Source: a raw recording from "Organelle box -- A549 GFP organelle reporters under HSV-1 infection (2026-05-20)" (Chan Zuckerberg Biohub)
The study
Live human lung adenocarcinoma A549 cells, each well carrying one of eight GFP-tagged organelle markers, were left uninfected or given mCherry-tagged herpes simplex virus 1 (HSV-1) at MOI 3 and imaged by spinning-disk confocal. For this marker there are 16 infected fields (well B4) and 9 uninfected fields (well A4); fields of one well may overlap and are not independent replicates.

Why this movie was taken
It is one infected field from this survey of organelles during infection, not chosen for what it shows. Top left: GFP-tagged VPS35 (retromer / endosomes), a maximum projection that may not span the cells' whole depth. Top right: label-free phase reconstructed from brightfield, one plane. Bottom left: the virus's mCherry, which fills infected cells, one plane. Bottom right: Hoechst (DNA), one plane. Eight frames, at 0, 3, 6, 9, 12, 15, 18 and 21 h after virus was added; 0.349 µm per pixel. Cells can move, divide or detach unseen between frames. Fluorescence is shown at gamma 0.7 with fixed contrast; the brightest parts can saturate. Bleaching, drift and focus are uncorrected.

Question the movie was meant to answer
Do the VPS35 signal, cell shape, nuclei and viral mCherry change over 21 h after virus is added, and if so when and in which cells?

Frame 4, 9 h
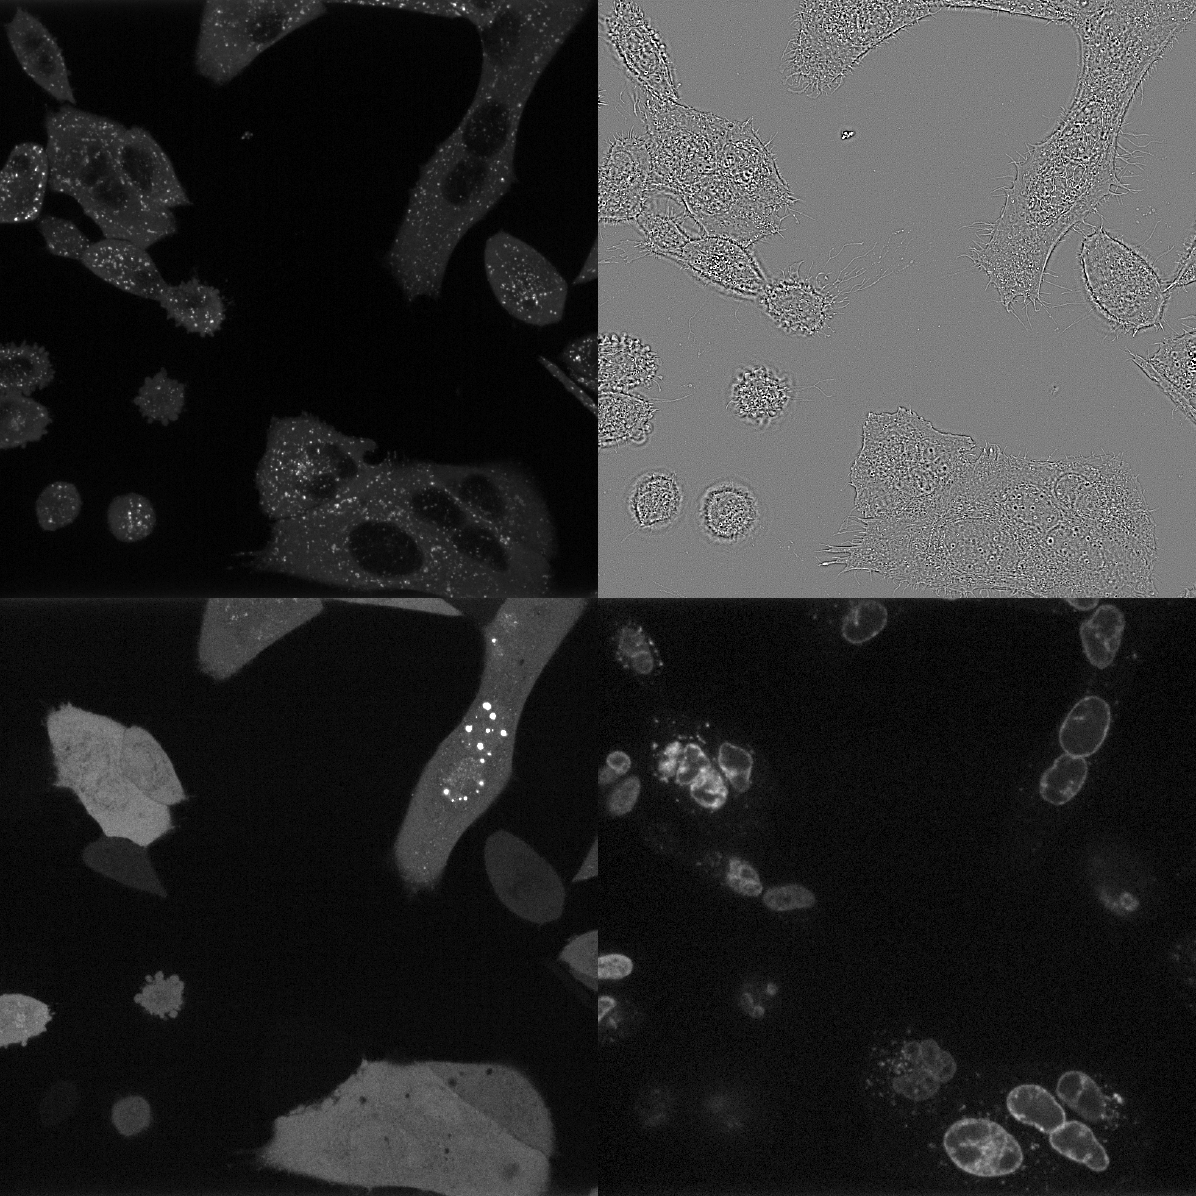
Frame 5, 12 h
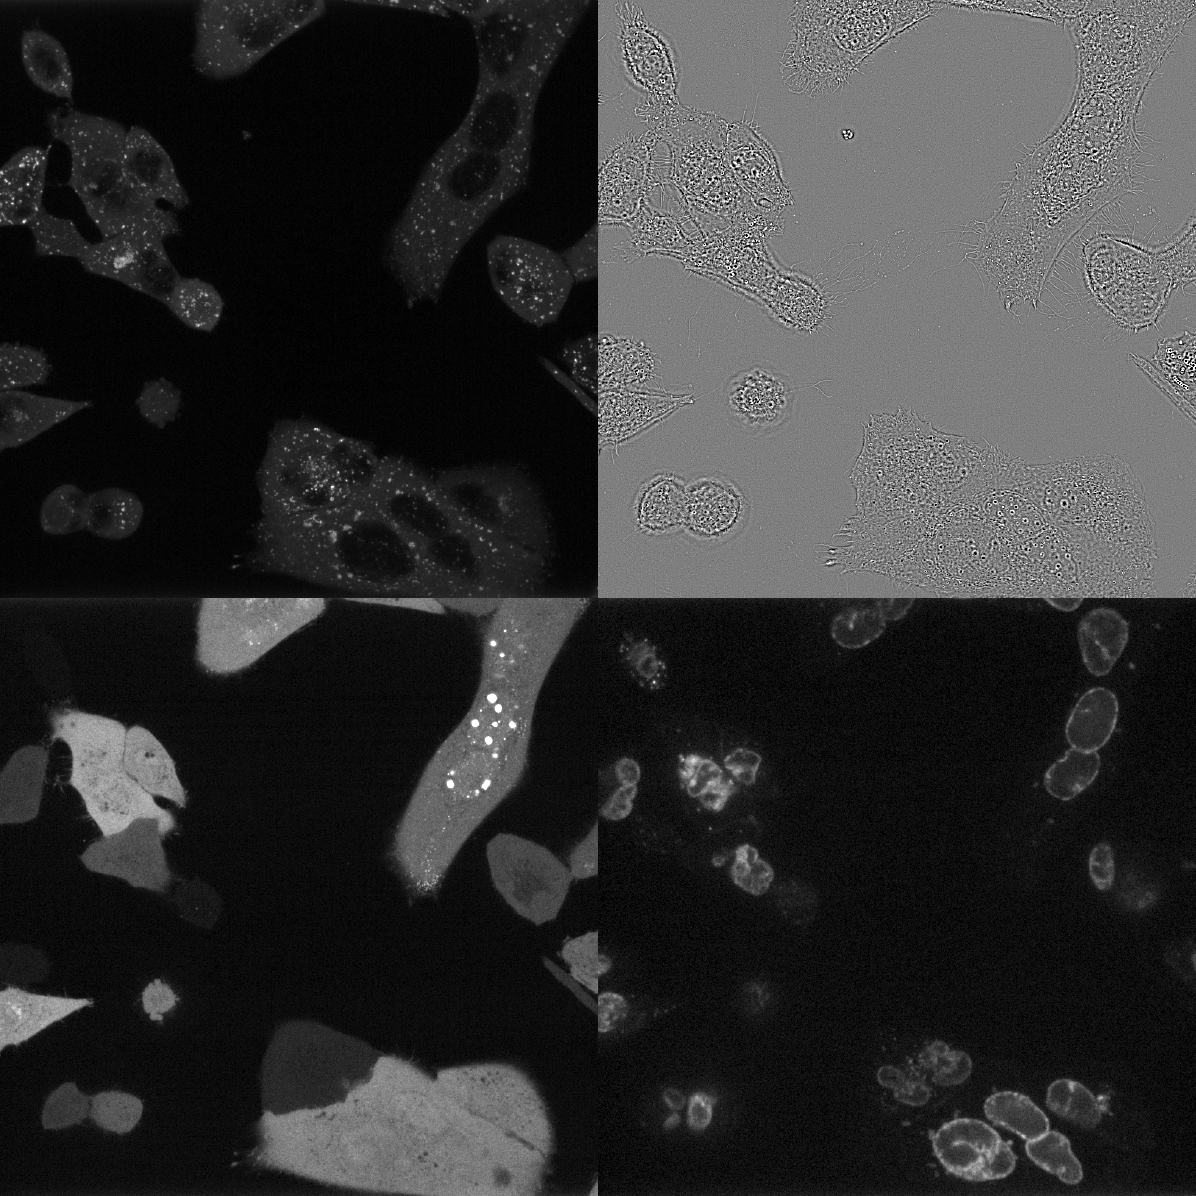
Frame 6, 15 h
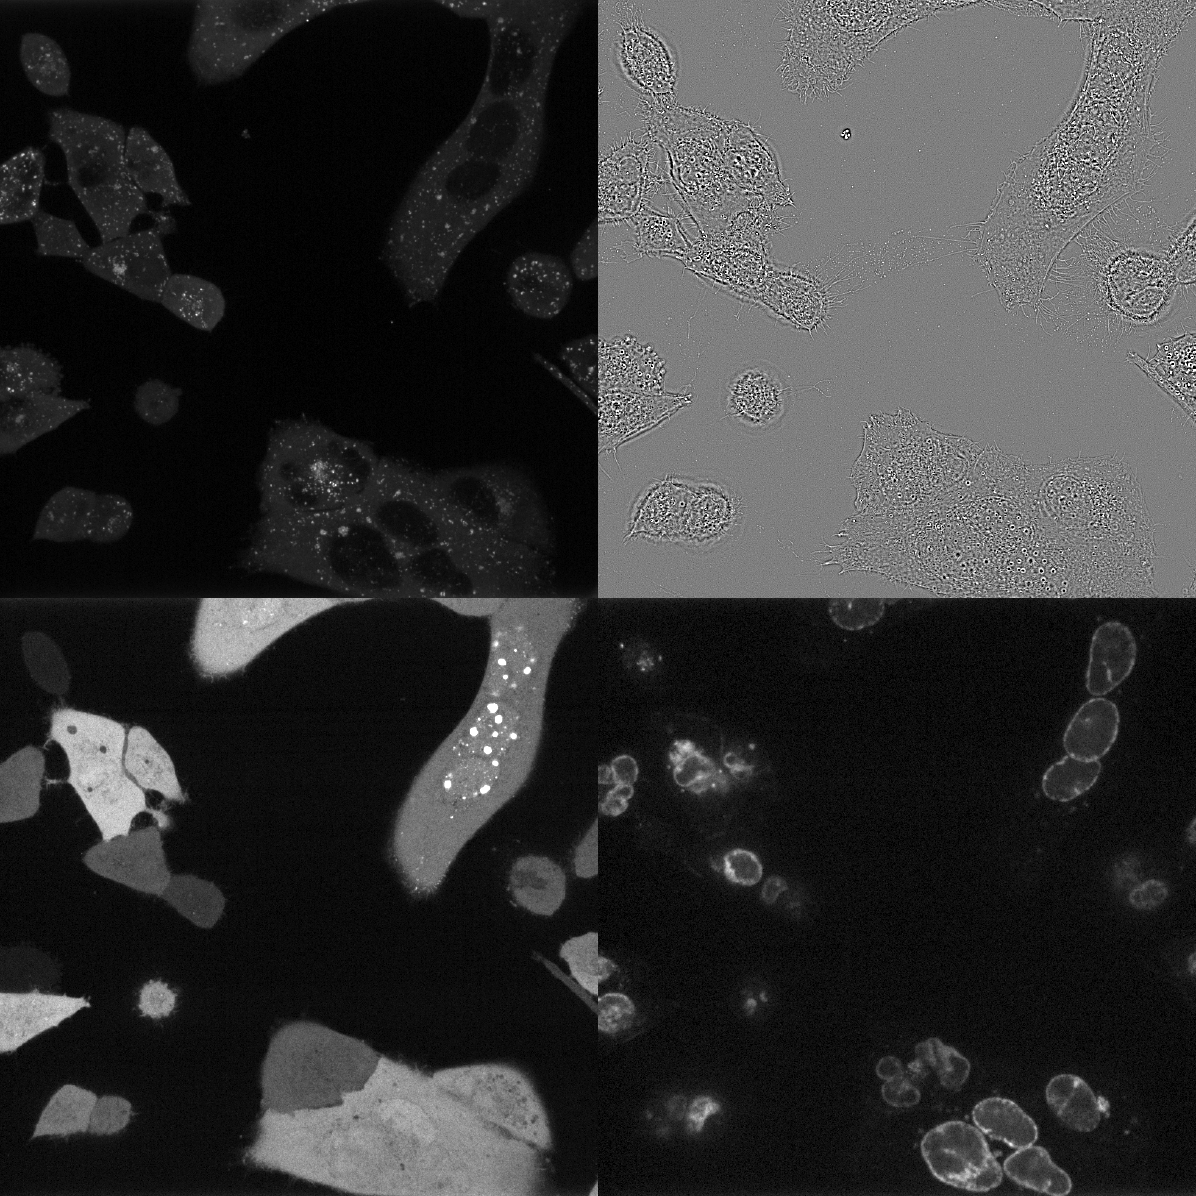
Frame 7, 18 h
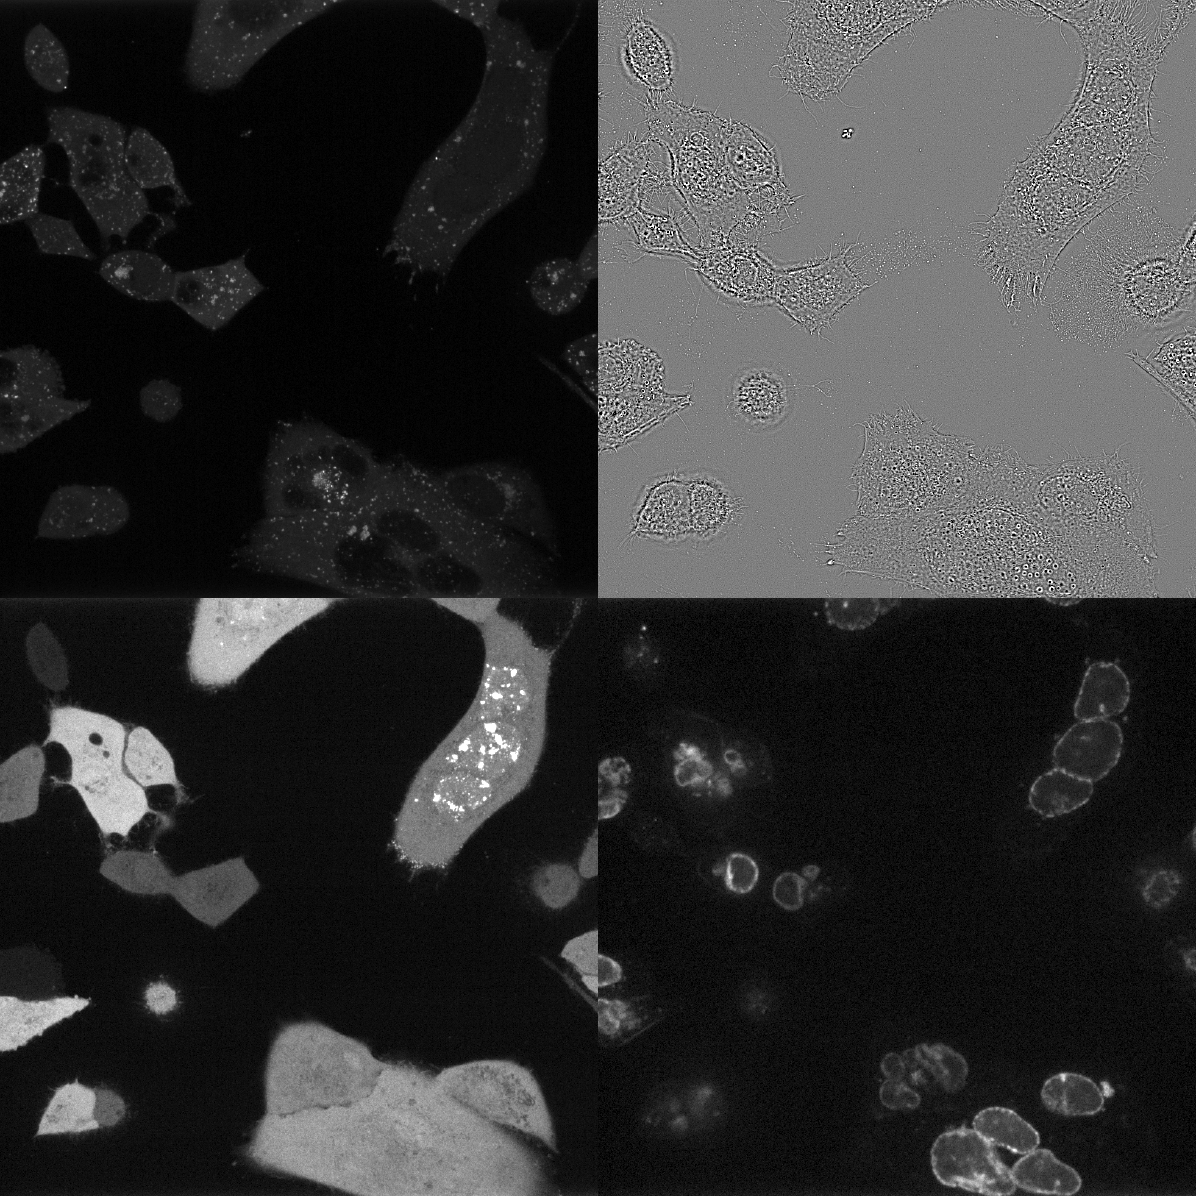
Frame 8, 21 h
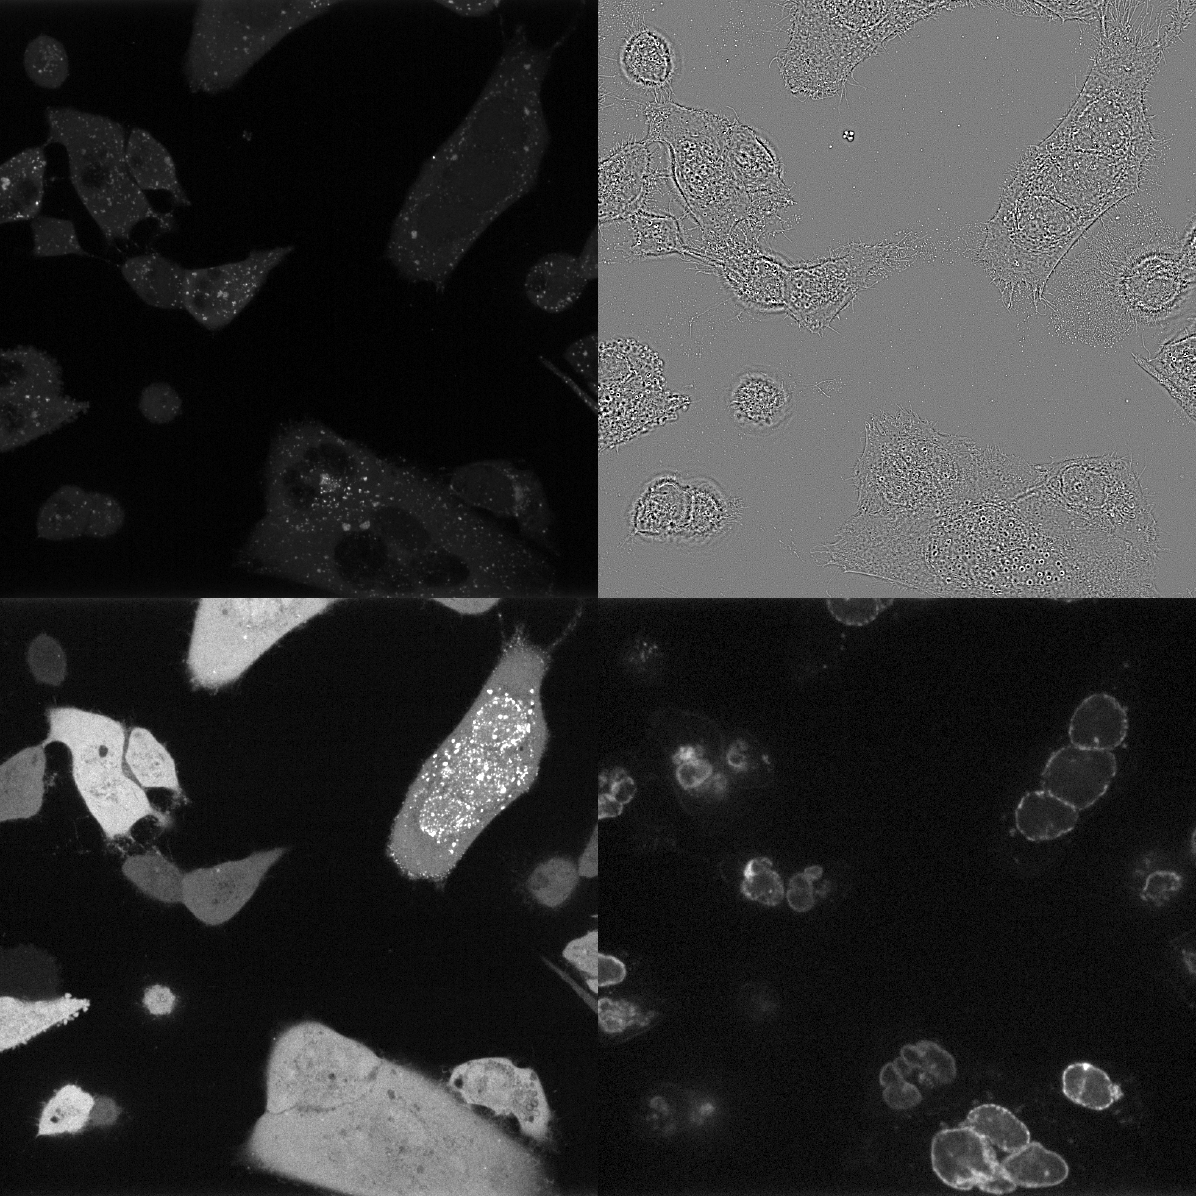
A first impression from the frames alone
Three nuclei in one shared cytoplasm lose their VPS35 shadow in the same interval, with chromatin rims intact. Seen: between 15 and 18 h VPS35 over the strand's nuclei rises by more than half and nearly matches the dimming cytoplasm, and the shadow stays absent at 21 h. Hoechst rims persist. The main lower-island cell, also multinucleate and strongly mCherry-positive, still excludes VPS35. Established: HSV-1 dilates nuclear pores and impairs the envelope in other work [PMC6584977]. Inference: nuclei may become permeable to a protein as large as GFP-VPS35, or to a GFP fragment, at a late stage that the shared cytoplasm coordinates. It falls in the same interval as the break-up of the mCherry bodies, so one event could drive both. The maximum projection could instead hide the shadow under cytoplasm.

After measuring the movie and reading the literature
Some infected nuclei abruptly fill with cytoplasmic GFP
Late in herpes simplex infection, a minority of cells let a green-tagged protein, normally kept outside the nucleus, appear inside it while the DNA outline stays closed; in three of eight followed cells this was a clear jump within three hours, and why it happens is untested.

What is not tested comes first. No optical section, inert reporter, pore marker or blot is available, so the cause is inference, and the best precedent on pore gating in HSV-infected cells could not be opened.

VPS35, a retromer subunit, sits on endosomes and diffusely in the cytoplasm; healthy A549 nuclei show as dark holes. The first reader's observation holds. All three nuclei of the infected strand cell go from a nucleus/cytoplasm ratio of 0.27-0.41 at 15 h to 0.79-0.84 at 18 h and stay at 0.84. Nuclear grey itself rises 1.6- to 2.4-fold, whatever the region used. Two of the three had begun to rise slightly before. The Hoechst rim stays closed.

The maximum projection could hide a nucleus under cytoplasm, and elsewhere in these fields it does: high ratios with many puncta over the nucleus occur in compact and rounded cells, and in a few uninfected ones. In the strand it is unlikely, because puncta over the nuclei fall from 0.9-5.3% to below 1% of pixels while cytoplasmic puncta do not. mCherry bleed-through is excluded.

It repeats in 3 of 3 further infected fields and 0 of 2 uninfected fields. Among unselected nuclei seen from 12 h on, 10 of 48 infected track fragments met the filling test against 0 of 71 uninfected. Three of those ten are not convincing by eye, and the test favours late frames because infected cells lose puncta. All infected fields share one well.

Is it abrupt? Of eight cells followed by hand, three (strand, A, C) show a clean jump with a later plateau; three more (B, D, F) jump by more than 0.3 but lack a baseline, a plateau or a fall in puncta; two rise gradually. 'Abrupt' means within 3 h.

The first reader's wider claims are weaker. Coordination by shared cytoplasm rests on one cell, and the island cell's nuclei appear to diverge. The island is not a clean negative: a neighbouring nucleus reaches 0.72. Coupling to break-up of mCherry bodies is one coincidence; other cells fill without prominent bodies.

My reading is that GFP truly enters some nuclei late in infection (about 88% for the three clean cells) and that a leakier nuclear barrier is the likeliest cause (about 50%), with release of a small GFP fragment the main rival (about 22%). Dilated pores in fixed HSV-1-infected cells (PMC6584977) and leaky envelopes in live parvovirus infection (PMC9773396) make this a new case of a known kind. What seems new is per-cell timing in live HSV-1 infection. The archive's GFP stacks could settle location; a blot and a large inert reporter would settle cause.

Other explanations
1. Cleavage to free GFP or a small fragment passing normal pores: about 22%. For: diffuse nuclear signal, falling total, and strand nuclei that begin to rise early. Against: the doubling within 3 h after hours of low values in 3 cells. Not testable here.
2. Projection: cytoplasm above or below the nucleus: about 8% for strand, A and C (puncta over the nucleus fall to 0.2-0.8%); it may well explain D and several rounded cells. It clearly occurs: high ratios with puncta appear in 15 of 173 early infected and 3 of 277 uninfected nucleus-frames, and C read 0.60 at 6 h, when its cell was compact, before 0.20 at 9 h. Caveat: infected cells lose puncta with time, so few puncta is weaker evidence late; in the strand, cytoplasmic puncta did not fall from 15 to 18 h.
3. Regulated import or blocked export of VPS35: about 12%. A nuclear pool is reported (PMC12147292).
4. Apoptotic leakage or early death: about 8%. Cells persist 3-9 h after filling; apoptosis was not measured, and it would overlap with leakiness.
5. mCherry or Hoechst bleed-through: below 2%.

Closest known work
Nearest opened: PMC6584977 (passages read). Wild-type HSV-1 in Vero cells dilates nuclear pores, seen at 12-16 h, dependent on Us3. Same: late envelope impairment in HSV-1. Differs: fixed-cell microscopy; no entry of a cytoplasmic protein into living nuclei in the passages read. Left as new: per-cell timing of lost exclusion of a GFP-tagged cytoplasmic protein in live cells.
PMC9773396 (opened): canine parvovirus raises nuclear-envelope permeability to EGFP at 24 h in live cells. Same kind of effect; other virus, small probe.
PMC2519620, Hofemeister and O'Hare 2008 (NOT readable; listed in PMC6584977): on nuclear pore gating in HSV-infected cells. From memory it reports gating largely kept, which would speak against permeability; unverified, so novelty and conflict stay open.
PMC3814971 (abstract opening only): parvoviruses cause nuclear envelope breakdown.
PMC7948757 (opened, passages): organelle stages in HSV-1-infected cells; no nuclear filling in passages read.
PMC12147292 (opened): nuclear pool of VPS35 in uninfected cells.
PMC5378911 (opened, passages): chromatin channels in HSV-1 nuclei.

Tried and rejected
First segmentation merged crowded nuclei and was not used; a check returned nothing. Rejected: mCherry bleed-through; bleaching or a global change (nuclei rise while cytoplasm falls and other nuclei in the frame stay dark); need for mCherry bodies.
Counter-evidence: the filling test was set after seeing the effect. A sweep (N/C above 0.55, 0.65 or 0.75 with puncta limits 2, 4 or 8%) kept uninfected at 0 of 277 throughout, infected early at 0-3 of 173, infected late at 14-25 of 84. Dropping the puncta rule raises uninfected to 2-9 and early infected to 8-27, so specificity depends on it, and late loss of puncta favours late detections. The detector also missed strand nuclei in some frames. A separate count without puncta rule gave uninfected ratios up to 1.27 in 3 nuclei. In cell A nuclear grey later fades (36, 32, 28). Infected cells B_4_6 four-nucleus, B_4_10 E and B_4_12 G never filled, though E crept up to 0.51.

